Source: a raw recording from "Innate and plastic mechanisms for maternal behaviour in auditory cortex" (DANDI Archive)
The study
The authors image calcium in excitatory or inhibitory neurons of the auditory cortex of female mice while playing pure tones, recorded pup distress calls, or calls morphed to be faster or slower. They ask how much of the cortex's sensitivity to pup calls is innate, and how co-housing with a mother and litter, and oxytocin, shape it.

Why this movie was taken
It is one of many raw recordings, not chosen for what it shows. It is a baseline session from a pup-naive virgin female (C57BL/6) before co-housing. One grey panel shows a calcium indicator (type not recorded) in inhibitory neurons in vivo; a cell brightens as calcium rises with firing. Pure tones in half-octave steps were played, but sound times are not stored, so no change can be tied to a tone. The clip covers 58.62 s (230 frames, about 0.26 s apart) from raw frames 732-965 of 1450. It is a centred running mean of 5 frames (1.3 s), lightly smoothed, with one fixed contrast and no motion or bleaching correction. Brief events are blurred in time; fine flickering grain is photon noise. Scale and orientation are not recorded.

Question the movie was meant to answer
Do inhibitory neurons in a naive female's auditory cortex change in brightness during a tone session, and if so which cells, when, and singly or together?

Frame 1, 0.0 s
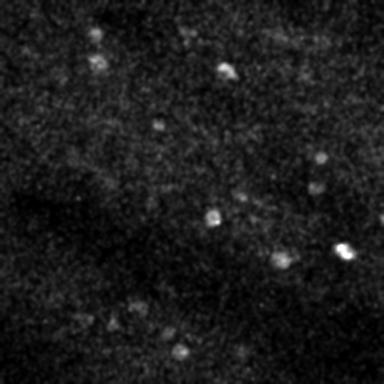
Inhibitory neurons are a minority in the cortex, known from other work to be roughly 10-20% of its neurons, and this sparse scatter of about fifteen detectable cell bodies fits a label restricted to them. They release GABA onto excitatory neurons and onto each other, setting how strongly and how selectively the auditory cortex responds to sound. When such a cell fires, calcium enters through voltage-gated channels, binds the indicator and brightens the soma, then is pumped out over roughly a second or more. The session probes whether these cells change during tones in a female with no pup experience, and whether they do so singly or together.

At this moment the cells differ widely. A compact, two-lobed cell is by far the brightest, a crescent-shaped one comes next, and several others are barely above the surrounding weave of dendrites and axons. One rounded soma has a slightly dimmer centre, as expected when indicator stays out of the nucleus. A single frame cannot separate high calcium from heavy indicator expression or good focus, so the brightest cell is not necessarily the most active. The darker swath through the tissue is probably a shadow from an overlying vessel, or sparsely labelled tissue.

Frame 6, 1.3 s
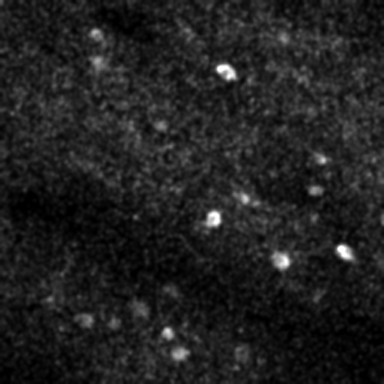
Several inhibitory neurons probably raise their calcium together over this second, though a slight shift of the tissue could explain part of it. The rounded soma near the centre, the crescent-shaped cell, the large soma near the two-lobed cell and a small cell in the lower group all brighten, with the small cell rising mainly toward the end. The surrounding weave of dendrites and axons also gains roughly a fifth in signal, as it would if many labelled neurites took up calcium at once. Shared excitatory drive, from sound or from a change in cortical state, could recruit such a set, but the 1.3 s averaging hides their true order.

The response is not uniform: the lower of the paired upper-left cells fades, and the two-lobed cell gains nothing. Inhibition between interneurons could produce such opposite changes. However, the somata also shift slightly together, the crescent fills toward a ring, and faint profiles emerge in the lower tissue, so brain movement has probably brought a slightly different depth into focus. Coordinated firing is therefore plausible but not established.

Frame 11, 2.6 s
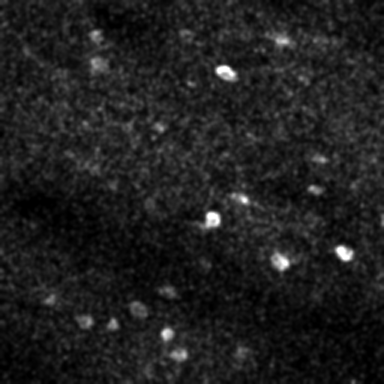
Several inhibitory neurons reach a shared peak near 2 s, which could be one brief recruitment but could equally be the tissue settling into a new position. The brightest small cell of the lower group continues its climb to about four times its starting signal at 2.0 s, then begins to fall. The central soma and the large soma near the two-lobed cell crest at 2.0-2.3 s, while the crescent-shaped cell holds a high level. A peak this brief suits calcium entering during a burst and then being cleared.

Movement competes strongly with that reading. The tissue slides sideways by a fraction of a cell width until about 2 s, and outlines change with it: the crescent closes further toward a ring, a pale soma in the lower group gains an edge around a dimmer, probably nuclear centre, and the lower of the paired upper-left cells broadens. Calcium entry would brighten a soma without redrawing its cross-section.

Two cells keep a different time. An elongated cell near the upper edge is still brightening at 2.6 s, while the upper of two small cells on the right fades after 2.0 s, as calcium clearance might produce. Both also change shape, so focus could explain them. The two-lobed cell stays bright without a distinct burst.

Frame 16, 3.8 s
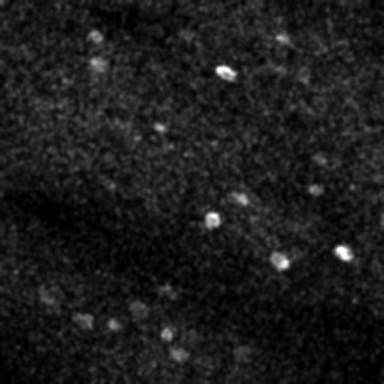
Most inhibitory neurons that change now lose brightness, but the imaged plane is probably still moving, so a shared fall in calcium is not established. The elongated cell near the upper edge dims after about 2.8 s and loses its drawn-out flanks. The central soma, its elongated neighbour and the brightest small cell of the lower group also fade gradually. Clearance of calcium after firing could produce this decline, whereas the two-lobed cell stays bright.

Neurites and outlines favour depth: the stub beside the central soma disappears while a faint thread, probably a dendrite or axon, emerges beside the crescent-shaped cell from about 3.3 s. The leftmost cell of the lower group spreads from a compact spot into a broad, pale profile, and the upper of the two right-hand cells becomes rounder as it dims, weakening its case as calcium decay. The elongated upper cell's rise and fall remains a candidate transient, but not a secure one.

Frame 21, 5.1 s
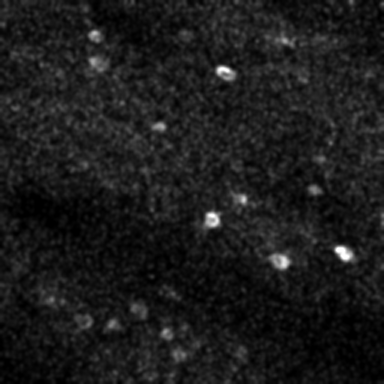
The inhibitory neurons show no convincing new firing; the imaged plane is probably moving through the middle of several somata. The crescent-shaped cell opens into a complete ring, and the central soma, the large soma near the two-lobed cell and a pale soma in the lower group also show clearer rims around dimmer centres, consistent with nuclei that exclude the indicator. A fall in calcium should dim the cytoplasmic rim too, yet the brighter cells keep theirs. Steadier tissue, and so less blur within the average, could also sharpen the rings.

A thin, beaded process, probably a dendrite or axon, emerges from about 4.6 s beside the two small right-hand cells. Calcium entry could reveal it, but its timing alongside the soma changes favours depth. The upper of those cells shrinks and fades further. The elongated upper cell also breaks from a compact body into a faint streak, so its earlier rise and fall now looks less like a calcium transient.

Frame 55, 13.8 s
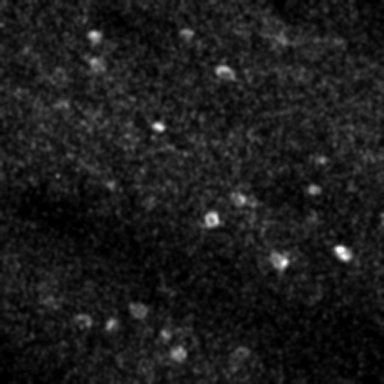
One inhibitory neuron probably fires twice here, about 5 s apart, while the neuropil around it brightens too. The upper of the paired upper-left cells jumps between 6.4 and 6.9 s, peaks at 7.4-7.7 s and is back near its earlier level by 8.7 s; it repeats this from 11.8 s, peaking at 12.5 s and ending by 13.8 s. It more than doubles each time and stays compact, as expected when calcium enters during spiking and is then cleared, and its lower partner does not follow. The weave of dendrites and axons gains about a quarter to a third with both events, so the cell may be answering a drive shared by many neurites.

The caveat is movement at the same moments. The two-lobed cell loses much of its signal around both peaks, and the small soma left of centre almost disappears near 7.7 s and dims again at 12.5 s. A depth shift could dim these cells while improving the upper-left cell's focus, though it would not so easily brighten neuropil across the field.

A round cell low in the lower group peaks at 8.2 s, is weak by 10.0 s and is bright again near 11.5 s. The second peak comes with rises in the central soma and a faint lower-group cell, so independent firing is only one reading.

The imaged depth still varies. The crescent-shaped cell reopens from a ring to an arc, and a pale soma near the upper edge becomes clearer. The small soma left of centre ends brighter, but its rebound follows the movement and is less secure.

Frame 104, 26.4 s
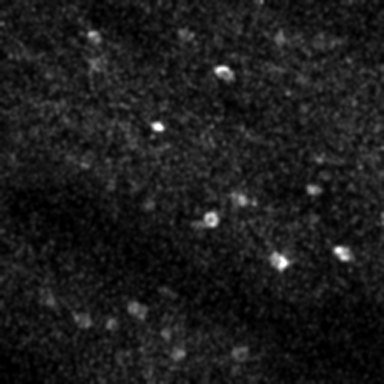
The upper cell of the upper-left pair brightens twice more, and its four events so far fall about 5 s apart, which favours a repeating drive over chance movement. It peaks at 17.7 s and again at 22.5-22.8 s, after rising within about half a second from 21.8 s, and is much lower by 23.8 s. The neuropil brightens with both events. A sound played on a fixed schedule could recruit the cell this way, but the tone times are unknown.

Movement keeps the same time, so it is not excluded. The two-lobed cell is weak at both peaks and recovers afterwards. As it recovers after the first, the round cell low in the lower group reaches a strong peak at 18.2-18.4 s together with the small cell above it and a faint cell nearby, which suggests refocusing. Near 22.5 s the same lower cells are almost lost, though they were already fading before the upper-left cell rose. Sounds can themselves evoke small, stereotyped body movements in mice (PMC9905016), so drive and movement could share one cause.

The small soma left of centre behaves differently. It holds a middling level through both events, then doubles between 22.8 and 24.3 s, stays near that level to about 25.6 s and is still brighter at the end than at 13.8 s. Sustained firing would do this, though refocusing may contribute. The central soma's stub has returned, so the depth still differs.

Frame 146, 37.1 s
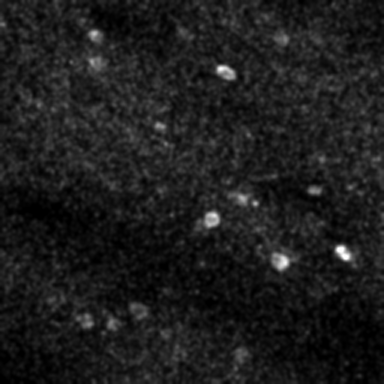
The small soma left of centre falls, rises once more and then fades, so it probably had a second, shorter bout rather than one long decline. It drops to about half by 29.4 s, recovers almost fully at 30.5-31.0 s, then declines to its weakest level here by 37.1 s. Renewed spiking would explain the rebound, but the two-lobed cell, the central soma, the pale soma near the upper edge and the round cell low in the lower group all brighten at 30.5 s as well. That set could be recruited together, or a plane returning through all of them could brighten them at once.

The upper cell of the upper-left pair is nearly quiet. It makes only faint rises near 28 and 33.3 s, about 5 s apart as its strong events were, and the neuropil lifts slightly near those times. If a regular drive continues, it now recruits this cell only weakly, as would happen if successive tones differ in how well they suit the cell.

The two-lobed cell dips near 27.5 and 33 s and recovers, so the movement also continues. The crescent-shaped cell has closed toward a ring while the central soma's dim centre has partly filled, so the plane probably cuts these cells differently.

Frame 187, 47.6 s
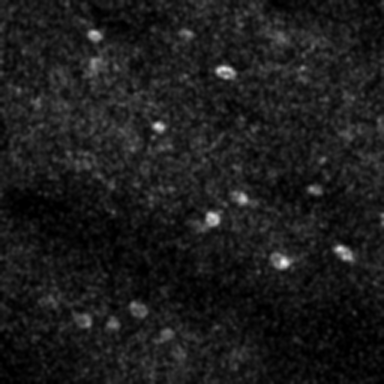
Several inhibitory neurons and the surrounding neuropil were probably active together near 43 s, the strongest sign of shared recruitment so far. A smaller version comes first: near 38 s the neuropil gains about 40%, the upper cell of the upper-left pair rises moderately, and the small soma left of centre peaks slightly later, at 38.7 s. At 42.5-43.3 s the neuropil nearly doubles from its level at 39.7 s, the upper-left cell jumps again, the elongated cell near the upper edge brightens, and a thin process appears. These two events are about 5 s apart, the same spacing as the earlier ones.

The small soma is not simply part of that volley. It starts climbing near 40 s and is already close to its peak by 41.2 s, more than a second before the upper-left cell and neuropil rise, so it probably receives another drive as well. The fall is also staggered: the neuropil and upper-left cell decline mostly by 44.5 s, while the small soma fades more slowly to about 46.5 s, consistent with prolonged firing or slow clearance.

Movement still contributes. The two-lobed cell dims from about 40 s to a low at 43.0 s. When it recovers at 44.5-44.8 s, the round cell low in the lower group and the central soma peak with it, so refocusing may explain that late rise. By 47.6 s the small soma remains brighter than at 37.1 s.

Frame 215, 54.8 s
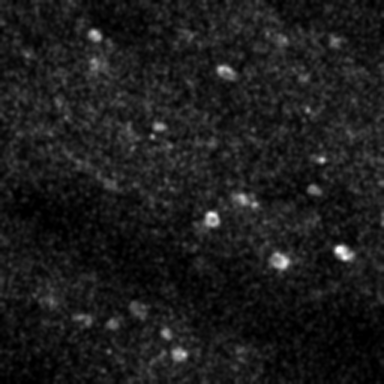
The upper cell of the upper-left pair probably fires again near 53.5 s, about 10 s or two of the earlier intervals after its last strong event, with only a faint rise between them near 48 s. It jumps from 52.5 s, peaks at 53.5 s and is back near its usual level by 54.8 s, while the neuropil brightens over the same period. A regular drive that recruits this cell strongly on some occasions and weakly on others would give this pattern.

The small soma left of centre peaks earlier. It recovers from a low at 49.9-50.2 s to a compact peak at 52.0-52.7 s and has faded by 53.5 s, so the two cells need not fire together as they seemed to near 43 s. Its fall coincides with dimming of the two-lobed cell, however, as it did near 12.5 s, so a depth shift could have cut its signal short. The two-lobed cell has recovered by 54.3 s while the upper-left cell is still bright. That lag fits calcium clearance after spiking better than refocusing alone.

The later changes favour depth. By 54.3 s the round cell low in the lower group brightens, but its neighbour tightens to a compact spot, and a soma near the upper edge and the upper right-hand cell appear with it. Its separate firing is therefore less convincing this time.

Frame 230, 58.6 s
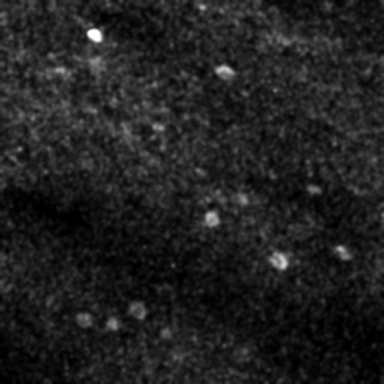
The upper cell of the upper-left pair brightens again about 5 s after its last event, keeping the regular spacing, so it remains the strongest candidate for real activity. It is dim at 56.8-57.3 s, rises sharply by 57.9 s and is brightest at 58.6 s. The neuropil gains roughly 45% in the same second, as it would if many labelled neurites took up calcium together. The clip ends before any calcium clearance shows.

The small soma left of centre again comes first: it becomes compact and brighter to about 57.6 s, then loses over half its signal as the upper-left cell rises. This repeats the order seen near 53 s and may reflect successive firing, but its fall again comes with dimming of the two-lobed cell.

Movement accompanies the change. A ring-like soma emerges beside the upper-left pair, then becomes a short streak; the round cell low in the lower group is lost, and the two-lobed cell weakens progressively from about 56 s. A plane sweeping through cells at different depths could therefore reproduce the order of the two cells, though it explains the field-wide neuropil rise and the regular timing less easily.

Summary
Inhibitory neurons release GABA and so shape how the auditory cortex responds to sound; firing admits calcium, which brightens their somata. In the first 5 s several somata and the neuropil crest near 2 s while the tissue is still settling, so recruitment and movement cannot be separated there. Afterwards one pattern dominates: the upper cell of the upper-left pair brightens strongly near 7.4, 12.5, 17.7, 22.5, 43 and 53.5 s, and again at 58.6 s without a visible decline, with weaker rises near 28, 33, 38 and 48 s. The spacing is close to 5.1 s, and the neuropil rises on the same beat, most near 43 s; each strong event more than doubles the cell's signal and lasts one to two seconds. The small soma left of centre does not follow this beat. It rose near 23 s and stayed high for a few seconds, rebounded near 30.7 and 38.7 s, was high again from about 41 to 44 s, and rose more weakly near 52 and 57.6 s. The two-lobed cell dims at most upper-left events and recovers after each until the last, which the clip cuts short, so movement remains entangled with activity; its low end level is one of these dips rather than clear bleaching.

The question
The movie answers this partly. Inhibitory neurons do change in brightness in this naive female. The upper cell of the upper-left pair changes repeatedly on a beat of about 5.1 s together with the neuropil, while the small soma left of centre changes mostly on its own time. Joint change of both cells is best seen at 42.5-43.5 s. The round cell low in the lower group usually peaks about a second after the upper-left cell, often as the two-lobed or neighbouring cells return, so refocusing may explain it. A regular beat is what a fixed sound schedule would produce, and other recordings from this study, across three mice in all, show neuropil brightening with similar spacing and roughly similar timing from the start of the recording. That makes sound-driven recruitment plausible, but sound times are not stored, so no event can be called a tone response, and a sound-evoked movement or another scheduled event remains possible. The 1.3 s averaging blurs order, and the brightest peaks reach the top of the display range, so their true sizes are unknown.

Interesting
First, the upper-left cell answers some beats strongly and others hardly at all. Tuning would do this if the tone changed each time and only some tones suited the cell; arousal or adaptation could do it too. I am confident in the beat and moderately so that it reflects neural activity. Aligning the events to the stimulus log would test it.

Second, the small soma holds its brightness for seconds off the beat, which may reflect sustained firing or slow calcium buffering in a particular interneuron class. I am moderately confident in the duration, less in the cause. Cell-attached recording during imaging, with subtype labelling, would test it.

Third, the two-lobed cell dims around most upper-left events. Sounds evoke small, stereotyped body movements in mice (PMC9905016), and movement can shift the imaged depth by several microns and change brightness by itself (PMC7318612), so a tone could drive the cortex and move it at once. Inhibition of the two-lobed cell by its neighbours is the alternative. My confidence is low; a calcium-independent marker with depth correction would test the first, and paired recordings the second.

